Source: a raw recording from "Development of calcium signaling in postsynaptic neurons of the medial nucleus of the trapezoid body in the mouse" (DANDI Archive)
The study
The authors image calcium in neurons of the medial nucleus of the trapezoid body (MNTB), an auditory brainstem relay driven by the calyx of Held, in slices from mice aged one day to three weeks. Hearing begins at about day 12. Transmitter receptor agonists or trains of electrical stimuli are given.

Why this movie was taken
It is one of many recordings made to compare calcium signalling across ages and receptors. Here GABA and glycine were applied to a slice from a male mouse at postnatal day 14. Times and doses of application are not stored. Left: widefield GCaMP fluorescence (brighter when calcium rises), not corrected for bleaching. Right: dF/F against the first 40 s, smoothed and roughly corrected for bleaching (black -2.8%, dark grey none, white +8.4%), background not subtracted. On the right, paired light and dark edges suggest movement, slowly darkening cells may be bleaching, and horizontal bands or uniform shifts may be optical. Motion is not corrected. 100 frames, about 6 s apart, cover 0 to 595.1 s (every second raw frame, pixels binned 4x4). Spatial scale is not recorded; the picture may be rotated or mirrored.

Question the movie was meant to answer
Does calcium in MNTB cells change when GABA and glycine are applied at this age, and if so in which cells, when and in which direction?

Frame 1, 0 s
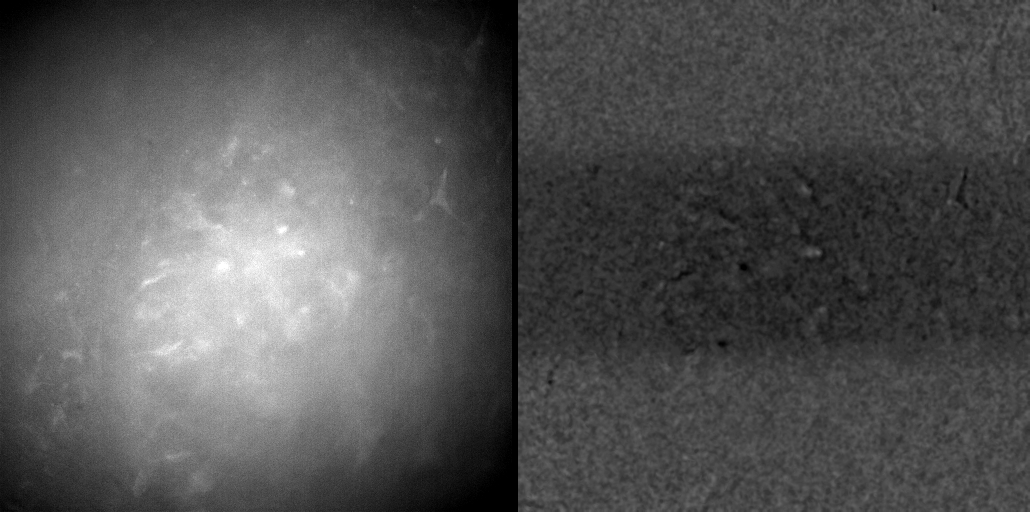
The MNTB is a sign-inverting relay: each principal neuron is normally driven by one giant glutamatergic terminal, the calyx of Held, and in turn sends glycinergic inhibition to other auditory nuclei. The neurons also receive GABA and glycine, whose receptors open chloride channels. In very young neurons, high internal chloride can make these transmitters depolarising, so that voltage-gated calcium channels open. As the chloride exporter KCC2 takes hold, the same currents hold the cell down or shunt it. At P14, about two days after hearing onset, I would expect mostly inhibition, so the drugs may raise calcium little, or lower it if cells have ongoing activity.

The slice appears near rest. GCaMP picks out a cluster of compact, soma-like bodies and short streaks, probably processes, over a haze of out-of-focus tissue, while a separate branched cell to one side could be a neuron or a glial cell. Brightness alone, which also depends on expression and depth, does not show that the brighter cells hold more calcium. No population-wide rise is visible in dF/F; a few spots sit slightly above or below their early mean, from small calcium fluctuations or tissue shift, and the broad dark band ignores cell boundaries, so it is probably optical.

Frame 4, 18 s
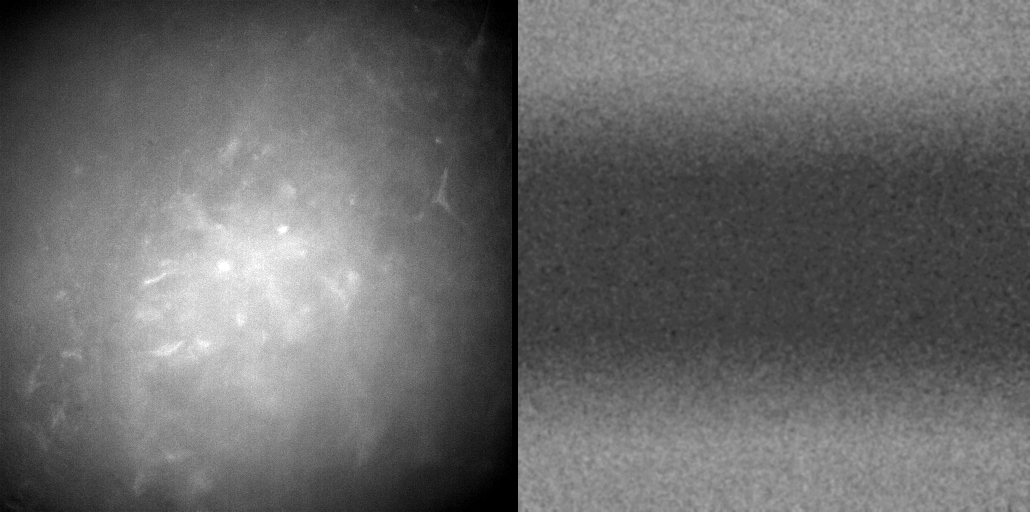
The MNTB cells stay near rest, with no calcium response that can be assigned to GABA or glycine. The few somata and processes that stood out from their early mean at the start converge on it together over about 12 s: one small bright body fades while a neighbouring soma and some streaks recover from slightly low values. Such opposite changes on a shared time course, with the branched cell's paired edges vanishing too, suggest the slice settling sideways or in focus more than calcium moving in individual neurons, though a small decay in the fading body cannot be excluded. All of this lies within the reference period, so values near zero are partly expected.

The sudden rise at 18 s spans straight bands across cells and empty neuropil alike, leaving the central cluster flat, so it is probably uneven illumination or readout. A quiet baseline fits neurons with little ongoing calcium entry, but cannot yet show whether chloride currents inhibit them.

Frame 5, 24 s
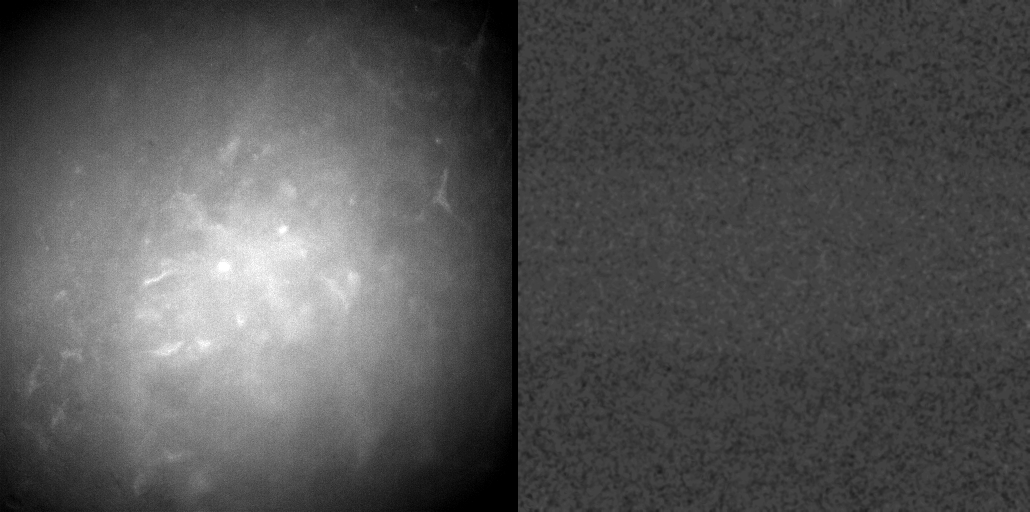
The MNTB neurons remain at rest, with no soma or process departing from its early mean. The rise seen at 18 s is gone within one 6 s step, and it vanishes from cells and empty neuropil together, along the same straight borders. A drug response could also be shared by cells and neuropil: in another recording of this set, DHPG at P7 raises somata and surrounding haze together. That rise, however, takes about a minute to level off and respects no straight border. The abrupt loss here therefore supports the earlier reading of an optical or readout flicker. The compact bodies, streaks and branched cell keep their places and relative brightness, so the slice also seems steadier than in the first seconds.

A flat baseline is what silent principal neurons with closed voltage-gated calcium channels would show, but frames 6 s apart could miss brief, spike-driven transients. It also leaves little calcium for an inhibitory chloride current to lower, so at P14 inhibition could pass unseen here, whereas a depolarising response large enough to open those channels should stand out.

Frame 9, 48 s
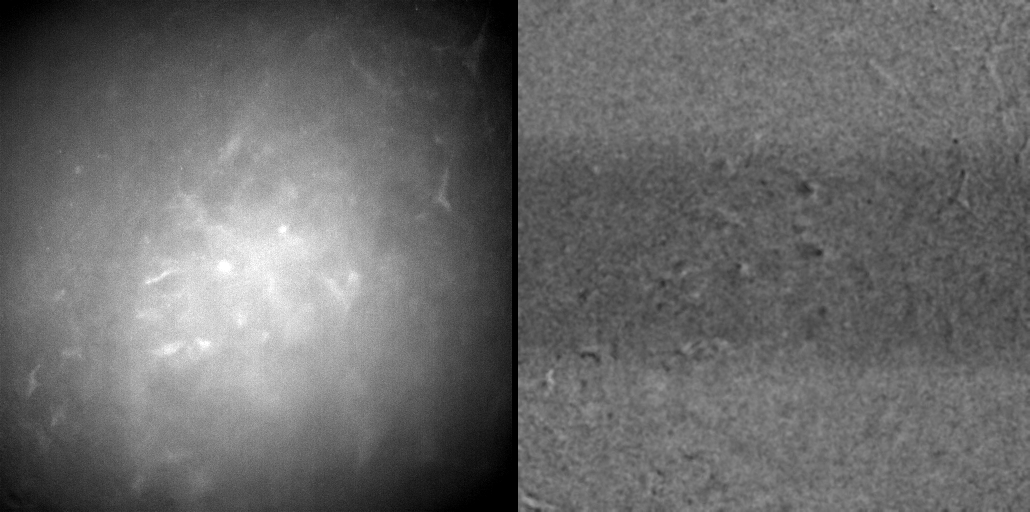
The MNTB neurons still show no calcium rise that could be assigned to GABA or glycine, but from 30 s a few small bodies near the cluster's centre dim progressively, most clearly by 42 s, and remain low at 48 s. A fall in resting calcium under inhibition could do this in principle. However, these bodies also lose definition, while other somata and streaks sharpen or brighten and light-dark edges reappear along the branched cell and the lower processes. Tissue sliding or tilting through focus explains these mixed changes better, so the steadiness I noted at 24 s was brief, perhaps just the midpoint of a continuing drift. A perfusion change could nudge the slice like this, but nothing here shows that one occurred.

The larger rise at 48 s fills the same straight-edged bands as at 18 s, including tissue without resolved cells. This time the cluster lifts too, by about 0.65%, but so does the cell-poor tissue beside it, by nearly the same amount. With no group of somata leading, the whole step is probably optical; a small diffuse calcium rise in the neuropil cannot be excluded.

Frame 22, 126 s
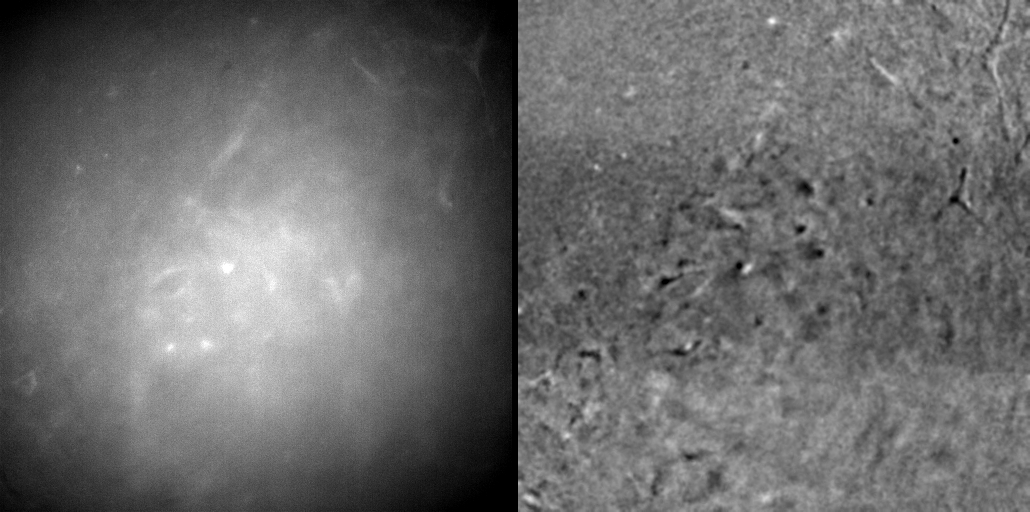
The MNTB neurons still give no shared calcium response, upward or downward, that could be assigned to GABA or glycine; the slice itself keeps moving. The brightest central soma gains a dark edge on one side and a light edge on the other, as a displaced cell would, and similar pairs grow along neighbouring processes; from about 114 s the tissue also begins to slip in a new direction. Depth changes too: one small bright body almost disappears and the branched cell dims, while another soma and a long process become clearer. This supports the continuing drift suggested at 48 s.

A few central bodies darken without an obvious light partner. Reduced calcium entry under chloride-mediated inhibition could do that, but their slow fading alongside the drift makes loss of focus more likely, and bleaching may add to it. The bands strengthen at 54 s, are absent from 60 to 114 s, and return at 126 s along their old borders, so they remain probably optical. Motion could now hide small inhibitory decreases, though a strong depolarising rise across many somata should still show.

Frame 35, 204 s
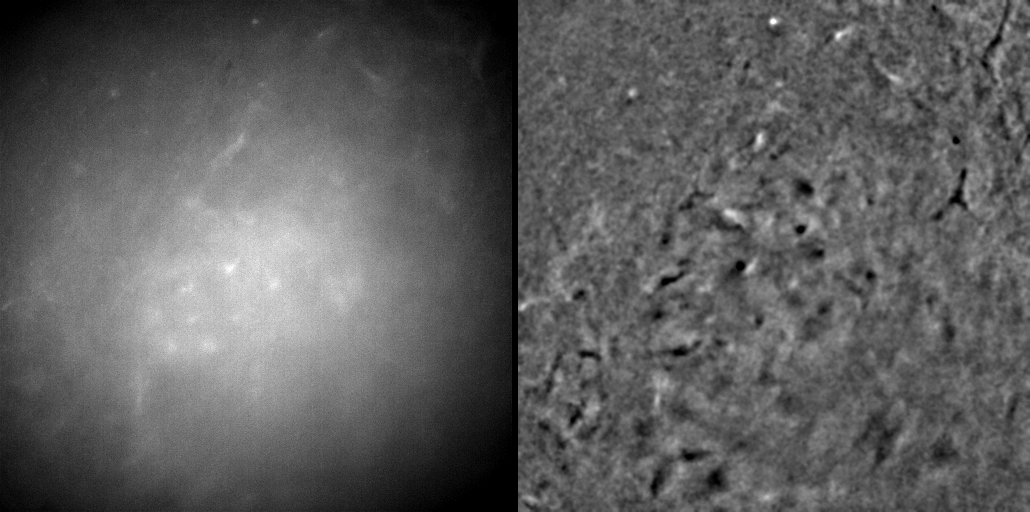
The MNTB neurons still show no shared calcium rise, which is what inhibitory or shunting chloride currents would give at P14, but also what neurons would show if the drugs had not yet arrived. What changes is mainly which cells lie in focus. The initially bright bodies, typically about 2% above their surroundings near 120 s, stand less than 1% above them by about 192 s. The brightest central soma shrinks and dims, the two bright bodies below it blur, and the branched cell nearly disappears, its light edge giving way to an almost wholly dark outline. Meanwhile a small body beside the central soma and parts of two long processes become clearer.

These changes build gradually. Sideways drift continues at about its earlier pace, by roughly a tenth of the central soma's width over this interval, while depth changes as well. Bleaching alone should dim cells and haze together rather than erase the difference between them. Falling calcium in the darkening somata is possible, but the branched cell and distant processes darken too, without a common onset that would suggest a drug response. The bands flare at 132 s, are gone by 138 s, flare again at 168 s and are gone by 180 s, across cells and neuropil alike, so they still look optical.

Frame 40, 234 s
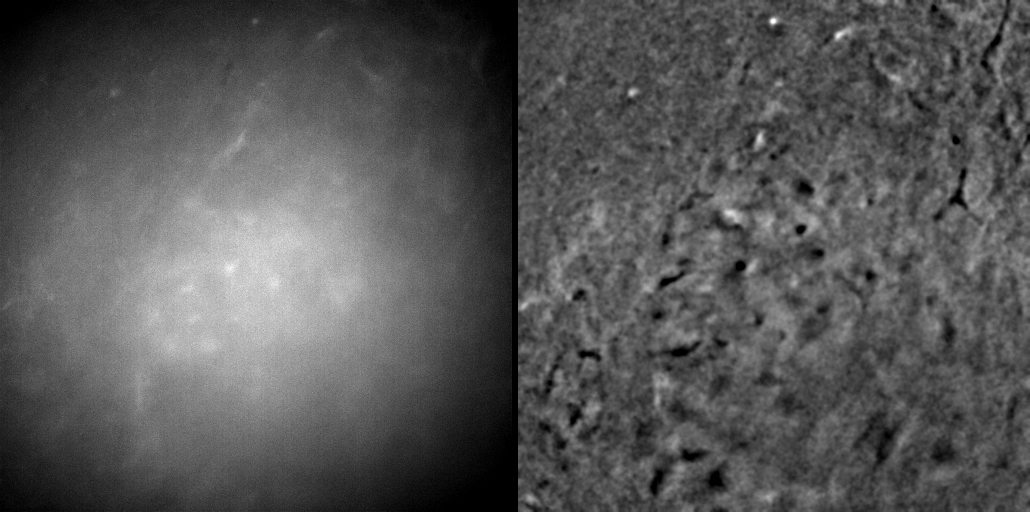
The MNTB neurons still show no shared calcium response, and little else changes over these 30 s. The clearest event is local: the bright body at the cluster's centre loses its sharp core, and its light side in dF/F fades steadily from about 204 to 234 s, while its dark partner persists. The two bodies below it also blur further. A neuron extruding calcium could dim like this, but these bodies lose definition together as the surrounding tissue nearly holds its level, so they are more likely still sinking out of focus. Small bodies on either side of the central soma stay in view, well separated from it, so they are probably distinct cells or processes that drift has brought nearer to focus.

Most other dark and light outlines, including the branched cell's, barely change, so the drift seems slower. With no banded flare in this interval either, a strong depolarising response should be easy to see. Its absence fits inhibitory or shunting chloride currents at P14, or drugs not yet present, but cannot separate them.

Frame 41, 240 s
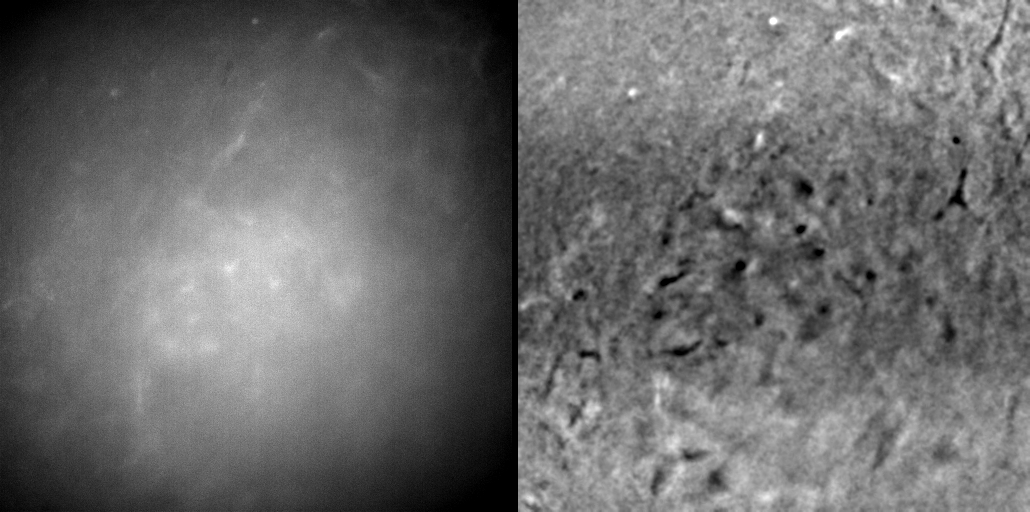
The MNTB neurons again show no calcium response that I can assign to GABA or glycine. Within one 6 s step, the tissue on either side of the cluster brightens in the same broad bands as in the earlier flares, while the cluster itself stays near its previous level. Somata, processes and unresolved neuropil in those bands brighten together, and the dark processes there keep their outlines on a lighter background. Sharing by cells and neuropil does not by itself exclude calcium, but a response to GABA or glycine has no reason to begin at the same straight lines each time and miss the cluster, where somata are densest. This is probably another optical or readout flicker.

The cells' own pattern barely changes: the central soma keeps its dark and light sides, and the branched cell stays dark. Drift therefore seems slow over this step. The cluster's relative darkness should not be read as inhibition, because it comes mainly from its surroundings brightening rather than from somata losing calcium.

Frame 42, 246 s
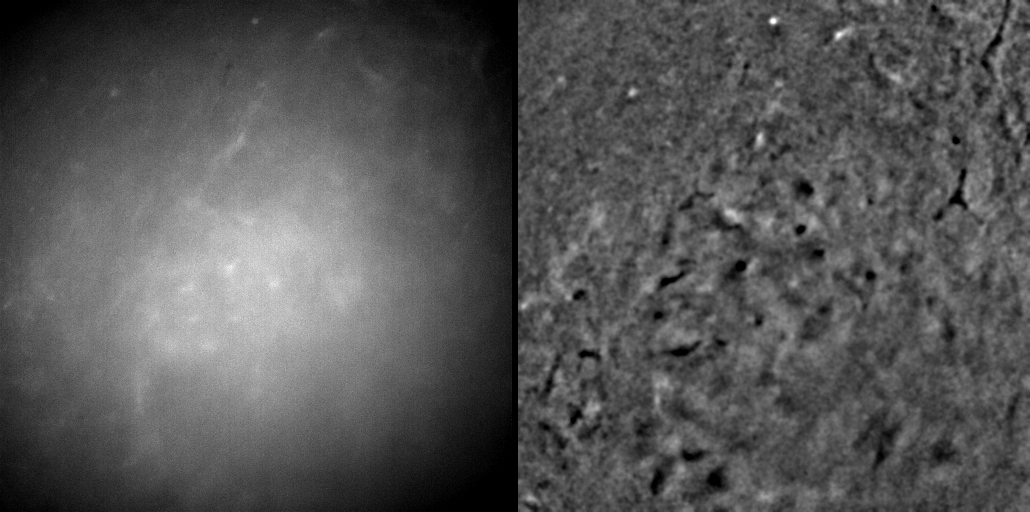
The MNTB neurons return to the state they were in before the flare, with no calcium response that I can assign to GABA or glycine. The tissue on both sides of the cluster loses its extra brightness within one 6 s step, while the cluster's somata barely change. Speed alone would not rule out calcium, since neurons can clear a modest load, and GCaMP can follow, within seconds. The stronger evidence is spatial: somata, processes and unresolved neuropil fall together, and no cell is left glowing or newly dark. The cluster now matches its surroundings, supporting the view that its relative darkness at 240 s was not inhibition.

The small dark bodies and processes keep their shape and depth through the flare, as do the central soma's paired sides. These differences are therefore stable, probably from accumulated drift and bleaching, and no neuron is visibly regaining or losing calcium over this step.

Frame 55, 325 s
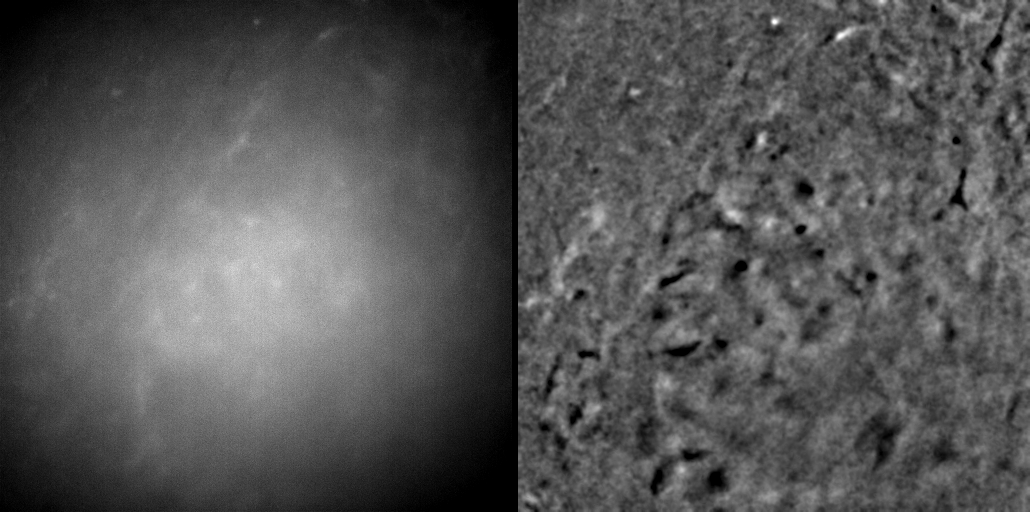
The MNTB neurons show no calcium response across these 79 s that I can assign to GABA or glycine, but the slice is clearly disturbed. From about 258 s the whole tissue slips sideways together, by about a sixth of the central soma's width, holds there until about 289 s, and returns by about 301 to 307 s. The dark spots that appear beside the long process above the cluster from about 289 to 301 s, around its persisting light spot, fit this return better than calcium leaving one compartment. Meanwhile the central soma and the bright bodies below it lose their remaining sharp cores, and a small body at the cluster's upper edge becomes clearer.

Over the same period the whole field lightens by about 1%, from 264 s to a peak near 283 s, and falls back by 301 s. A drug response could be shared by neuropil: DHPG in a P7 recording of this set raises somata and haze together, though by about 16%. Here cell-poor tissue rises nearly as much as the cluster, and the somata do not stand out. The coincidence with the slip suggests a bath or focus disturbance, possibly a solution change, but a small diffuse calcium rise cannot be excluded. Most dark bodies keep their shape, giving no sign of a shared recovery or new inhibition.

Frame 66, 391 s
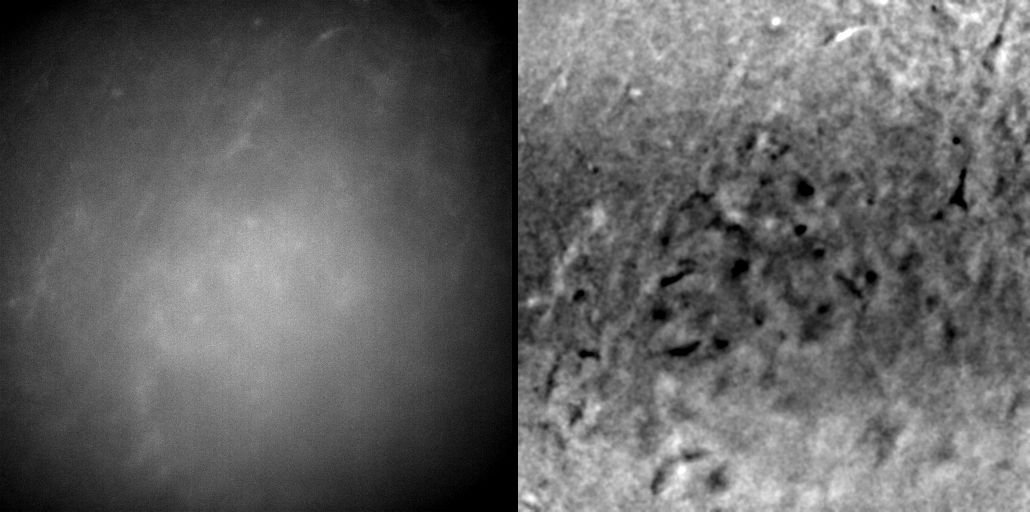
The MNTB neurons hold almost the same calcium pattern from 325 to 379 s, with no rise or fall shared across somata that would mark a GABA or glycine response. The dark bodies keep their size and depth, and the branched cell and the long process above the cluster keep their outlines, although the tissue still creeps sideways by about a twentieth of a soma's width. One short process beside a dark body on the cluster's flank does change: separate dark specks join into a continuous streak by about 349 s and stay joined. A small body and process outside the cluster brighten gradually too. Local calcium changes in opposite directions are possible, but a slight focus change is more likely because neighbouring somata follow neither.

By 391 s the broad bands are back on both sides of the cluster, lifting somata, processes and neuropil together, so this is probably the same optical flicker. With motion so slight before it, a strong depolarising rise should have stood out. Its absence fits mature, inhibitory chloride currents, but equally neurons that have received no drug.

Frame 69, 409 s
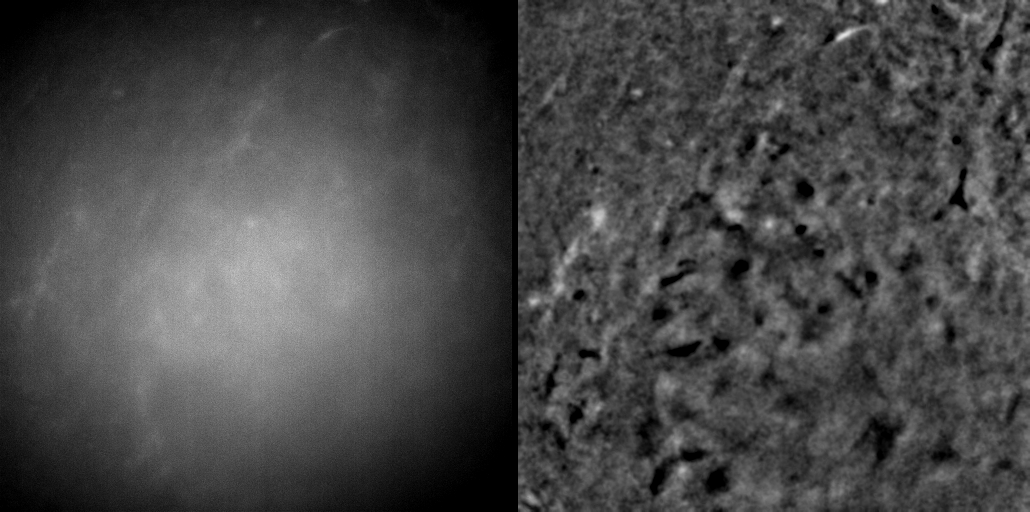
The MNTB neurons show no calcium change of their own as the banded brightening fades, so there is still no response that I can assign to GABA or glycine. This episode outlasts the one at 240 s: the bands hold through 397 s, weaken by 403 s and are gone by 409 s. A decline over about 12 s would suit neurons or glia clearing calcium, so timing argues less strongly against biology here. Space still does: somata, processes and cell-poor neuropil fall together on both sides of the cluster, while the cluster's own bodies change little. An optical or illumination change remains more likely, so "flicker" is too brief a term for this one.

Several bodies and processes beyond the cluster look darker at 409 s, but they were already visible inside the bright band and simply lose its added light. That is not new inhibition. The branched cell and the cluster's dark bodies keep their outlines, so drift is slight, and a strong depolarising rise should have been visible.

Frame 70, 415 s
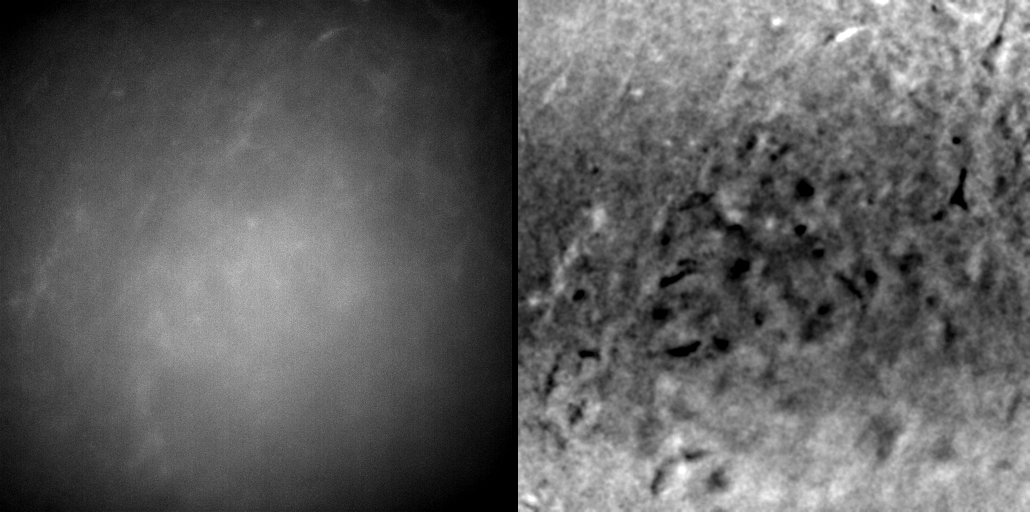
The MNTB neurons still show no calcium change that I can assign to GABA or glycine. The banded brightening returns within one 6 s step, just after fading at 409 s, and again lifts somata, processes and cell-poor neuropil together on both sides of the cluster. Synchronous neuropil activity could in principle recur like this, but it should follow cells or fibre paths rather than broad bands, so an optical or readout cause remains more likely.

Inside the cluster, the dark bodies keep their size and depth, and the short process on its flank stays a continuous streak. Larger dark bodies below the cluster look paler only because the band adds light over them, so they are not regaining calcium. The branched cell also holds its outline, so the slice barely moves. With the cluster nearly still, a strong depolarising rise in its somata should be visible; a small inhibitory fall could still be missed.

